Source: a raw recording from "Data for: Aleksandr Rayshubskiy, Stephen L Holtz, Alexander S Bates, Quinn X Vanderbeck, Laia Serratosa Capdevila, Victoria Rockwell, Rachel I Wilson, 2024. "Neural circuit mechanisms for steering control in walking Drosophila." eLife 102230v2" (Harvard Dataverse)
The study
The paper concerns neural circuits for steering in walking Drosophila. This part of the deposit holds 177 two-photon volumetric trials of the central complex, from four experimental and four control flies. File names suggest pump puffs (presumably ATP) meant to activate P-EN1 neurons through the ATP-gated channel P2X2 while E-PG compass neurons are imaged; this is inferred.

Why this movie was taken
It is one control trial, inferred to carry P2X2 without a P-EN1 driver, in a living fly probably tethered on a ball. Top: green is channel 1 (inferred GCaMP6f in E-PG neurons, 60D05), magenta is the red detector (source unknown). Bottom: green dF/F, same field, black-red-yellow-white for 0 to 1.0; baseline is each pixel's 20th percentile. 250 frames, 0.2421 s each, 0 to 60.5 s. Inferred puffs: 5.0, 12.3, 17.2, 21.7, 27.8, 33.3, 38.6, 41.7, 43.0, 43.2, 44.3, 49.8, 55.6 s. Each frame averages 3 volumes of 16 planes, so depths overlap; smoothed, no motion correction, so brain movement can change dF/F. This recording is dim: scattered dF/F mottling is mostly noise. Neuropil, orientation and scale are not given; walking is not shown.

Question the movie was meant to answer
In a control fly, does the green signal change over time or around the puffs, and if so where?

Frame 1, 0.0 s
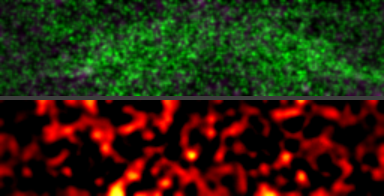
The E-PG compass neurons of the central complex appear here as a faint, broad arch of presumed GCaMP6f signal, with two fuller flanks around a dark centre that the field cuts off below, and thin strands leaving both outer ends. The neuropil is not identified and depths are averaged, but this is probably the upper part of the ellipsoid body ring: other flies in the same data set show a similar arch with the same outer strands, and in some the ring closes around the dark centre. In other work, each E-PG neuron links one wedge of the ellipsoid body to one glomerulus of the protocerebral bridge, and recurrent excitation with broad inhibition holds a single bump on the ring that tracks heading. P-EN1 neurons receive E-PG output in the bridge and project back to the ellipsoid body with an offset, so they push the bump around as the fly turns.

ATP opens the P2X2 cation channel and depolarizes whichever cells express it. This control probably lacks the P-EN1 driver, so puffs should not drive P-EN1 neurons; a response locked to them would suggest leaky expression, native ATP receptors, mechanical sensation or brain movement.

The first inferred puff is 5 s away, so the E-PG population is at rest from stimulation. No distinct compass bump stands out: small dF/F patches lie both on and off the arch, as photon noise would give, and even the strongest, at the field's lower edge where dF/F runs high, cannot be called calcium activity.

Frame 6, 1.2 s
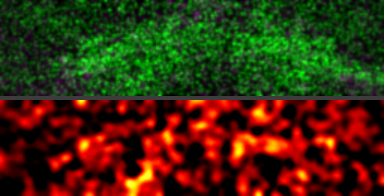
The E-PG population shows no sustained change before the first inferred puff, so this interval serves as resting baseline. The arch keeps its two fuller flanks and dimmer middle, and a connected dF/F patch appears on one flank at 1.2 s, over arch that also looks brighter in the raw signal. That overlap makes a brief rise in calcium possible, but the patch was not there as a connected shape a quarter of a second earlier, and similar spots come and go elsewhere, including off the arch.

In other work, an E-PG bump persists through recurrent excitation even when a fly stands still, and moves smoothly when it turns. A bump here should therefore hold or drift across neighbouring frames, whereas these patches reshuffle. The strong patch at the lower edge likewise fades and returns in shifted places, which favours noise or slight brain movement over activity in one group of cells. A weak bump could still be hidden by the dim signal and averaged depths.

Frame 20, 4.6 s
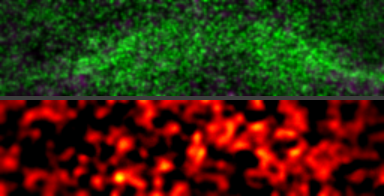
The E-PG population remains at baseline up to the first inferred puff, with at most a weak, brief rise on one flank. The patch noted at 1.2 s breaks up within about half a second, so it was not a stable compass bump. The better candidate comes later: on the same flank but lower and further out, dF/F strengthens at 3.4 s, still overlaps that region at 4.1 s in a changed shape, and is weaker by 4.6 s. GCaMP6f decays over a few hundred milliseconds, so a short burst of E-PG firing could last this long.

No partner rises on the opposite flank. If this is the ellipsoid body, a single bump would be expected on one side only, so the one-sidedness does not count against a weak glimpse of the heading bump, though it is too faint and short-lived to call one. Slight brain movement is as likely, since the flank's outer strand also varies in sharpness. Any rise here precedes the 5.0 s puff and so cannot be a response to it.

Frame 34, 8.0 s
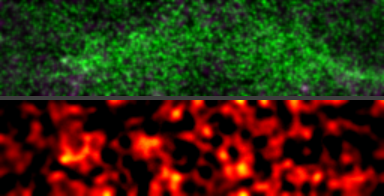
The E-PG population shows no sustained response to the first inferred puff at 5.0 s. At 5.1 s one flank carries brighter dF/F patches over a fuller raw signal, but equally strong spots sit at the field's upper and lower edges, and the flank patch has broken up by 5.8 s. Patches elsewhere keep reshuffling through 7.5 s. Cells depolarized by ATP through P2X2 would probably stay elevated in the same place for longer, so this fits a control without P-EN1 drive.

The result is weak evidence, though. In other work, P-EN1 activation mainly shifts the E-PG bump, and with no bump visible here a small shift would go unseen.

At 8.0 s a connected patch covers the outer end of the opposite flank, where the raw signal also brightens. Coming 3 s after the puff, it is unlikely to be a direct response. A brief E-PG calcium rise is possible, but whitish pixels there show red-detector signal too, so slight brain movement could also explain it.

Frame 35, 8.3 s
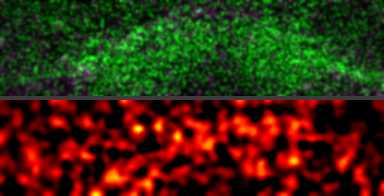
The E-PG population shows no lasting activity here, and the candidate rise on the outer flank at 8.0 s does not hold. By 8.3 s its connected dF/F patch has broken into weak fragments. GCaMP6f usually takes a few hundred milliseconds to decay in fly neurons, so a real calcium rise that strong should have left a fading remnant of the same shape. Photon noise or slight brain movement now looks more likely than E-PG firing. Movement gains some support because the whitish pixels where the two detectors overlap also look rearranged, and the arch's upper border is crisper on that flank.

A few compact dF/F spots now lie between that flank and the middle of the arch. They could suggest a bump sliding inward, but they are separate, appear within one frame and come with no clear raw brightening. The next inferred puff is 4 s away, so this reshuffling serves as a measure of unstimulated variability.

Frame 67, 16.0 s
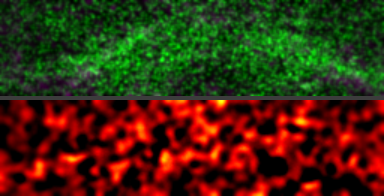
The E-PG population shows no clear, lasting response to the second inferred puff at 12.3 s. dF/F is weak just before it, at 12.1 s, and both flanks stay within their usual scatter for the next half second. At 13.1 s one flank as a whole is about 12% brighter for a single frame, and patches lie along the arch at 13.4 s and on both flanks at 14.8 s, falling back to ordinary mottling by 16.0 s. A small, diffuse E-PG calcium rise is possible, but the patches change place between those times, and one flank carried a similar string at 10.9 s, before the puff.

Slight brain movement is at least as likely. The arch has been sliding slowly, by about 1% of the field's height since the start, and at 14.8 s the brightest patches include narrow streaks near its outer strands, as a shifting edge would produce. In other work, ATP acting on P2X2-expressing P-EN1 neurons displaces the E-PG bump. No bump forms or travels here, which fits a control without P-EN1 drive.

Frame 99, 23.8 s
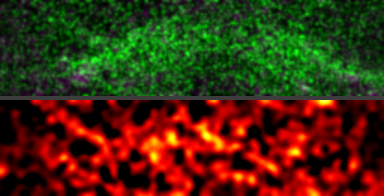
The E-PG population gives no clear, repeatable response to the inferred puffs at 17.2 and 21.7 s, though a weak, diffuse rise cannot be excluded. At 17.3 s, too soon for much GCaMP6f signal to build up, dF/F is scattered in compact spots. At 18.7 s a connected patch lies along the upper border of one flank, but by 19.9 s the brighter patches sit elsewhere on that flank, so no group of cells stays active. Averaged over its whole area, that flank runs about 6% brighter from 17.5 s to past 23 s than just before the first puff. The step is well timed but tiny, the tissue off the arch brightens somewhat too, and no such step follows the second puff.

After the second puff, patches gather on the upper arch at 22.6 s and more strongly across its middle and inner flanks at 23.8 s, while the field's outer ends stay weak. Their confinement to the arch makes a small E-PG calcium rise more plausible than for patches off it. They still change shape between those times, and the arch sits displaced by about 1% of the field's height, so brain movement remains as likely. Neither a stable compass bump nor a steady displacement appears, which is consistent with absent P-EN1 drive.

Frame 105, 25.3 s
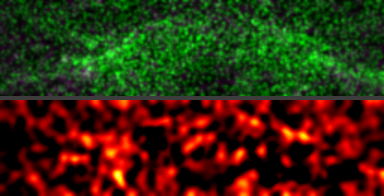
The E-PG population drops back to scattered, baseline-like signal, so the diffuse rise suspected at 23.8 s was not sustained. Its connected dF/F over the middle and inner flanks is largely broken up a quarter of a second later, faster than GCaMP6f usually decays in fly neurons, which makes a real calcium rise that broad less likely.

A small spot on the arch's upper border, between one flank and the middle, is more persistent. It recurs near the same place from 24.1 s, swells into a brighter cluster at 24.8 s, shrinks at 25.0 s and is nearly gone by 25.3 s. A brief burst in a few E-PG neurons could produce that fading. However, the spot sits on an edge whose sharpness varies, and pale pixels there at 25.0 s carry red-detector signal too, so slight brain movement is at least as plausible. Coming more than 2 s after the 21.7 s puff, it is unlikely to be a direct ATP response, and it does not travel as a bump would during a turn.

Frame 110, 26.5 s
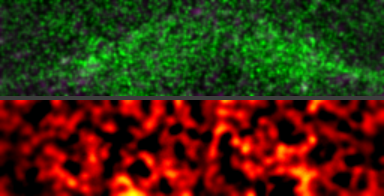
The E-PG population stays at its unstimulated baseline, with one brief local candidate but no compass bump. A compact dF/F spot on the lower inner part of one flank appears at 25.5 s and enlarges in nearly the same place by 25.8 s, as a short burst in a few E-PG neurons might produce. By 26.0 s its core has collapsed and the area just below it is dark. That loss within a quarter of a second is faster than GCaMP6f usually decays in fly neurons, and the raw signal shows no matching bright focus, so noise or slight brain movement is more likely.

At 26.5 s a connected patch lies low on the opposite flank, where the raw signal also looks fuller. A small calcium rise there is possible, but it has lasted only one frame, and pale pixels nearby include red-detector signal, so a shift of the tissue could explain it. It precedes the 27.8 s puff, so it cannot be an ATP response to it.

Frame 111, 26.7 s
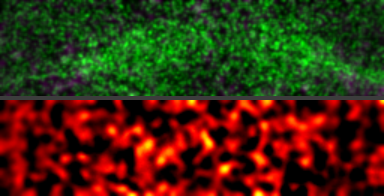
The E-PG population remains at unstimulated baseline, and the candidate rise low on one flank at 26.5 s does not hold. Its connected dF/F patch is gone a quarter of a second later, leaving much of that area dark, whereas GCaMP6f should have left a fading remnant of a real rise that strong.

Several compact spots now lie on the inner part of the other flank and toward the middle of the arch, where dF/F was weak before. The raw signal on that inner flank also looks somewhat fuller, so a small calcium rise there is possible. However, the spots are separate and have lasted one frame, and nothing links them to the lost patch as a travelling bump would.

The arch's outer strands also look sharper on both sides, which suggests a slight shift of the brain through the imaged depths. With the next inferred puff about 1 s away, this is spontaneous variability, not an ATP response.

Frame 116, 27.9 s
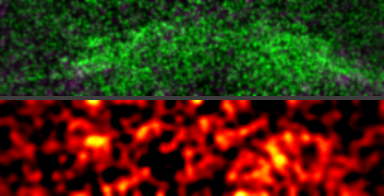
The E-PG population stays at baseline up to the inferred puff at 27.8 s, then shows a broader dF/F rise across one flank at 27.9 s, which is the best-timed response candidate so far. The flank was mostly weak at 27.7 s; now connected patches cover its inner and lower parts, where the raw signal also looks fuller, and the flank as a whole is about 12% brighter. This timing alone does not rule out a puff effect: in a trial of the same study with P2X2 in P-EN1 neurons, one flank starts to brighten within about a quarter of a second of each puff. There, however, dF/F climbs past 1 within about a second. One frame of a weak rise cannot separate ATP-driven firing from a spontaneous E-PG rise or a puff-induced brain shift. A compact spot on the opposite outer flank matches a small raw focus, but it too has lasted only one frame.

Before the puff, a small spot near the arch's middle recurs from 26.7 to 27.5 s, jittering back and forth before fading by 27.7 s. A few E-PG neurons may have been active, but the spot does not travel steadily as a turning bump would.

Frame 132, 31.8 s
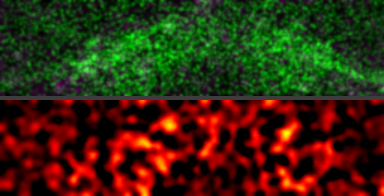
The E-PG population may show a brief rise after the 27.8 s puff, but no lasting response or travelling bump. The flank that brightened at 27.9 s drops back to baseline at 28.2 s, then brightens more strongly at 28.4 and 28.7 s, by about 15% averaged over the whole flank, and is down to scattered spots by 29.2 s. The dip within a quarter of a second is too abrupt for one GCaMP6f transient, so the frame at 27.9 s may be noise or a separate event. The two-frame rise about 0.6 to 0.9 s after the puff, with its half-second fade, is better supported. The opposite flank does not change. The earlier puffs gave no matching response, however, so spontaneous E-PG firing is as likely as any effect of the puff.

Brain movement also remains possible: the thin outer strand of the opposite flank becomes traceable farther outward from 29.2 to 30.6 s, then fades. On that flank's upper border, a compact spot with a raw focus at 28.7 s recurs nearby at 29.2 s and is weaker by 29.9 s, perhaps a few active E-PG neurons or a shifting edge.

By 31.8 s, patches again gather on that flank, where the raw signal is fuller. This comes 4 s after the puff, so it is probably not a direct ATP response.

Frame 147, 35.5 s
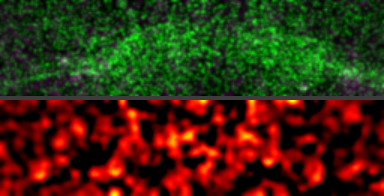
The E-PG population again shows no clear response to a puff. At 33.5 s, about 0.2 s after the inferred 33.3 s puff, dF/F is no stronger across the flanks than before it, and by 34.3 s it is mostly scattered. The rise near the 27.8 s puff is therefore not repeated, which favours spontaneous firing or brain movement as its cause. The patches gathered on one flank at 31.8 s are largely gone by 32.6 s, slow enough for GCaMP6f to decay, but similar ones return there at 33.0 s, before the puff.

A bright spot near the arch's middle at 34.3 s is followed by patches nearer that flank at 35.0 and 35.5 s. A weak E-PG bump could drift this way, but their shapes differ and patches also appear across the midline at 35.5 s.

Pale foci at that flank's outer end and low on the opposite flank recur in place at 33.0 and 35.5 s, when red-detector signal overlaps them. They are probably fixed structures moving through the imaged depths.

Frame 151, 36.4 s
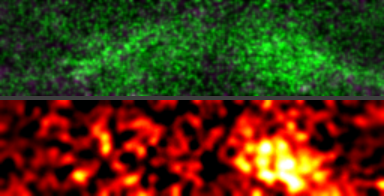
The E-PG population now shows the strongest candidate calcium rise so far, confined to one flank of the arch, the one with the pale focus low on it. The flank begins to brighten at 35.7 to 36.0 s, low and outer patches coming first; by 36.2 s its inner part is about 20% above usual, and at 36.4 s a broad, connected dF/F region, near the top of the scale at its core, fills its inner and middle parts. The raw signal of the whole flank jumps by nearly 40% while the opposite flank stays within about 2% of its usual level, so noise is an unlikely explanation.

Synchronous firing in many E-PG neurons could raise GCaMP6f this quickly. A shift of the brain through the imaged depths cannot be excluded, but it would have to brighten one flank's interior and leave the other unchanged.

The rise comes about 3 s after the 33.3 s puff and before the next, so it is probably spontaneous. Its one-sidedness is what a single heading bump on the ellipsoid body ring would give; in another control fly of this data set, such a bump fills one flank at a time. In the bridge, by contrast, E-PG activity forms one bump on each side (PMC5440168). Gradual fading in place would support calcium.

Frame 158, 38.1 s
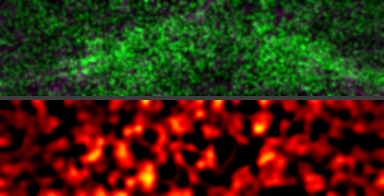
The E-PG population probably did fire a brief, spontaneous burst on one flank, because the dF/F rise of 36.4 s fades largely in place. The flank as a whole falls from nearly 40% above its usual level to about 20% at 36.7 and 36.9 s and about 15% at 37.2 and 37.4 s, and has broken into ordinary mottling by 37.7 s. A decline over about a second suits GCaMP6f decay, perhaps with some firing continuing, better than photon noise.

The strongest patches shift toward the upper inner flank by 36.9 s, then lie lower again at 37.4 s, so no steady bump travels. The opposite flank stays at its usual level throughout, which fits a single bump on a ring. The rise could therefore be the heading bump, seen only while it is strong, though it disappears here without reappearing elsewhere on the arch. Brain movement may contribute, but the flank's outer strand as a whole does not brighten with the rise.

By 38.1 s scattered patches appear on the opposite flank, no clearer than earlier flicker. The 38.6 s puff has yet to come, so the population enters it near baseline.

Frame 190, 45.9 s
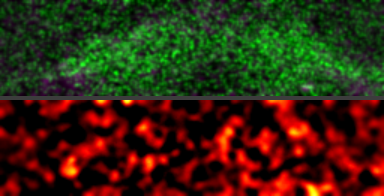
The E-PG population produces a second clear candidate rise after the inferred 38.6 s puff, on the flank opposite the 36.4 s rise. That flank brightens by about 10% at 39.1 s; at 39.6 s connected dF/F covers its middle and inner parts, low and up toward the arch's middle, and the whole flank is about 20% brighter. It falls to about 12% at 39.8 s and is near its usual level by 40.1 s, while the other flank stays flat. Several frames of build-up and fading in one region favour E-PG calcium over noise. A single heading bump reappearing on the other side of the ellipsoid body would look like this, though no bump is seen crossing between them. The peak lies about 1 s after the puff, so a response is possible, but a bump moved by the fly's own turning is at least as likely.

The puffs from 41.7 to 44.3 s evoke no sustained response. At 42.0 s there is only scattered mottling; at 43.2 s patches spread across the arch's middle over fuller raw signal, but little remains by 44.7 s. Repeated ATP acting on P2X2-expressing cells would probably build up a lasting rise, so this fits a control.

The pale focus low on the flank of the 36.4 s rise is more distinct from about 42.5 s, and dF/F is bright over it at 45.9 s. Because red-detector signal overlaps there, a fixed structure moving through the imaged depths is likelier than E-PG firing.

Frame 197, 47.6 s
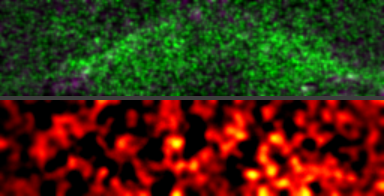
The E-PG population may produce a weak, spontaneous rise on the flank that carries the pale low focus, the same flank that rose at 36.4 s. A compact dF/F spot in that flank's lower part at 46.7 s becomes a broader patch in almost the same place by 47.1 s, over fuller raw signal. It weakens at 47.4 s, and several patches occupy the lower flank at 47.6 s. Averaged over the whole flank the rise is only 5 to 9%, against nearly 40% at 36.4 s, but regional persistence for nearly a second suits GCaMP6f better than one-frame flicker.

A slight brain shift could contribute: the pale focus is harder to see at 47.1 and 47.4 s and distinct again at 47.6 s, while the opposite flank's upper border sharpens. The opposite flank as a whole stays at its usual level, and its spot at 47.6 s was not there a frame earlier.

The rise begins over 2 s after the 44.3 s puff, making a direct ATP response unlikely.

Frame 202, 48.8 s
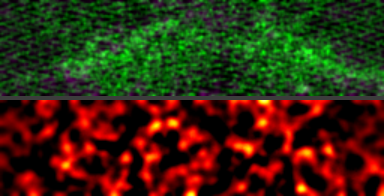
The weak rise on the flank with the pale low focus subsides, leaving the E-PG population near baseline about 1 s before the next inferred puff at 49.8 s. At 47.9 s dF/F is still raised on this flank, now strongest in its upper inner part, where the raw signal is also bright; the flank as a whole stays about 7% up at 48.1 s and is back at its usual level by 48.4 s. Counting from 46.7 s, the episode lasts over a second, so a small spontaneous calcium rise that fades as GCaMP6f decays remains plausible. The upward shift is a single step that is not continued, so it does not show a travelling bump, and the opposite flank gains only short-lived spots.

From 47.9 s the whole field, on and off the arch, carries fine streaks from detection noise, so single spots and edges here say little about cells. The pale focus flickers within that noise; in the red detector it is still present at 48.6 s, so its fading gives no good evidence that the brain moved.

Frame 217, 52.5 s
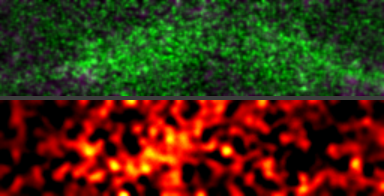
The E-PG population shows no clear response just after the inferred 49.8 s puff, but a broad calcium rise may be starting at 52.5 s on the flank opposite the pale low focus, the one that also rose at 39.6 s. dF/F stays weak at 50.1 s and only scattered at 50.5 s, which is where a direct ATP response should have been building, although streaky detection noise until about then lowers sensitivity. By 52.0 s it is still ordinary mottling, then at 52.5 s connected dF/F covers that flank's middle and inner parts, with the whole flank about 12% brighter. That extent makes noise alone unlikely, and synchronous E-PG firing could raise GCaMP6f this fast. A spot recurring on the inner flank from 50.5 to 52.0 s might be early activity, though it shifts about.

At nearly 3 s after the puff, spontaneous firing is likelier than ATP drive. The opposite flank does not rise, as expected if one bump sits on one side of the ring. Brain movement remains possible, since the arch's borders change sharpness and the pale focus flickers. Slow fading in place would favour calcium, as it did after 36.4 s.

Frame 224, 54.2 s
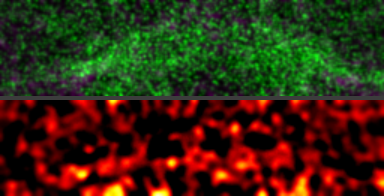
The E-PG population on the flank that brightened at 52.5 s returns toward baseline over about a second, so a brief spontaneous burst remains plausible. Its broad dF/F region is already thinner at 52.7 s, with one strong patch low on the flank. Separate upper and lower patches persist there at 53.0 s, the flank as a whole is still about 7% up at 53.2 s, and only ordinary mottling is left by 53.5 s. This regional decline suits GCaMP6f decay, though the patches rearrange as they weaken, so the case is weaker than after 36.4 s.

A second, smaller rise on the same inner flank at 53.9 s does not hold. By 54.2 s much of that area is dark, too abrupt for calcium clearance. At the same moment the flank's outer strand sharpens, thin strands appear along the arch's lower edge, and bright dF/F lies over that edge, so the brain has probably shifted slightly. No bump travels along the arch, and the 55.6 s puff is still ahead.

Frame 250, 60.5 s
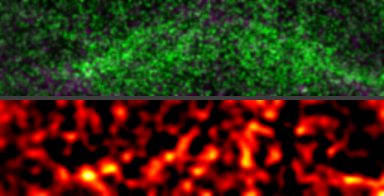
The E-PG population ends the trial without a clear response to the last inferred puff at 55.6 s. Moderate dF/F covers the arch's middle and the inner part of the flank with the pale low focus at 56.4 s, but patches of similar strength were already there at 55.2 s, before the puff, and most are gone by 57.3 s. Averaged over each flank, the 1.5 s after the puff is no brighter than the 1.5 s before it.

At 58.3 s a connected patch lies low on the opposite flank. It is lost by 59.5 s, when patches gather on the first flank instead, without a bump travelling between them. A dF/F streak recurs along that flank's outer strand. The arch has slid by about 1% of the field's height since 54 s, so the streak is most likely the strand's edge moving over pixels that were dark before. Red-detector background off the arch is also about half again as high as early in the trial with no matching green rise, so it is not E-PG calcium.

Across the trial, rises such as those at 36.4 and 39.6 s are brief, one-sided and not reliably tied to puffs. This fits a control without P-EN1 drive, though small bump shifts would have been missed.

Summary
In other work, E-PG neurons hold heading as one bump of activity on the ellipsoid body ring, kept up by recurrent excitation and broad inhibition, and P-EN1 neurons push the bump around during turns. Here the presumed E-PG arch, probably the upper part of that ring, keeps two fuller flanks around a dark centre from 0 to 60.5 s, and no bump persists or is seen travelling along it.

Mostly the population stays near a noisy baseline. The strongest candidate calcium rise fills the flank with the pale low focus at 36.4 s, nearly 40% above its usual level, and fades largely in place by 37.7 s, as GCaMP6f decay would. The opposite flank rises by about 20% at 39.6 s, after a weaker start at 39.1 s, and is back by 40.1 s; it rises again by about 12% at 52.5 s and fades by 53.5 s. The first flank also rises weakly at 28.4 to 28.7 s, about 15%, and from 46.7 to 48.1 s, under 10%. Each rise leaves the other flank nearly unchanged. Slow sliding of the arch, about 1% of the field's height one way by 15 s and 2% the other way by the end, makes edges and outer strands flicker but does not account for the flank rises.

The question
The movie answers this mostly. The green signal does change over time, on one flank of the arch at a time, most convincingly at 36.4 to 37.4 s, then at 39.1 to 39.8 s, and less so at 52.5 to 53.2 s. It shows no repeatable change around the puffs: averaged over all 13, each flank is within 1% of its pre-puff level in the following 1.5 s. Two rises are well timed, at 28.4 to 28.7 s after the 27.8 s puff and at 39.6 s after the 38.6 s puff, but they lie on opposite flanks and other puffs give nothing similar. In a trial of the same data set with P2X2 in P-EN1 neurons, every one of seven puffs raises the same flank, starting within about a quarter of a second and exceeding a dF/F of 1, whereas two other puffed control trials show no reliable response. This fits a control without P-EN1 drive. It does not prove that puffs have no effect: puff times are inferred, movement in depth is uncorrected, and with no visible bump a small shift would be missed.

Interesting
First, the rises are one-sided and change sides, from one flank at 36.4 s to the other at 39.6 s. In another control fly of the data set, one bright bump alternates between the flanks in the same way, so these may be glimpses of the heading bump, visible only when it is strong. Unequal input or tilt of the brain are alternatives. Confidence is moderate. Separating the planes and comparing bump position with the fly's turning would test it.

Second, no stable bump appears between the rises. The E-PG population may be weakly active, or the bump may sit in the part of the ring outside the field, or dim signal and depth averaging may hide it. The last is likeliest. Showing the fly a rotating visual cue, with brighter expression, the whole ring in view and walking recorded, should reveal a bump if the circuit is working.

Third, the pale foci, such as the one low on one flank at 45.9 s, stay in place all through and carry red-detector signal. They are probably fixed structures, perhaps trachea, autofluorescent tissue or a labelled process; confidence is moderate that they are not E-PG firing. The red background off the arch also climbs by about half, mostly after 40 s, without a green rise; its source is unknown. Imaging a fly without GCaMP, or an anatomical stack, would identify the foci.

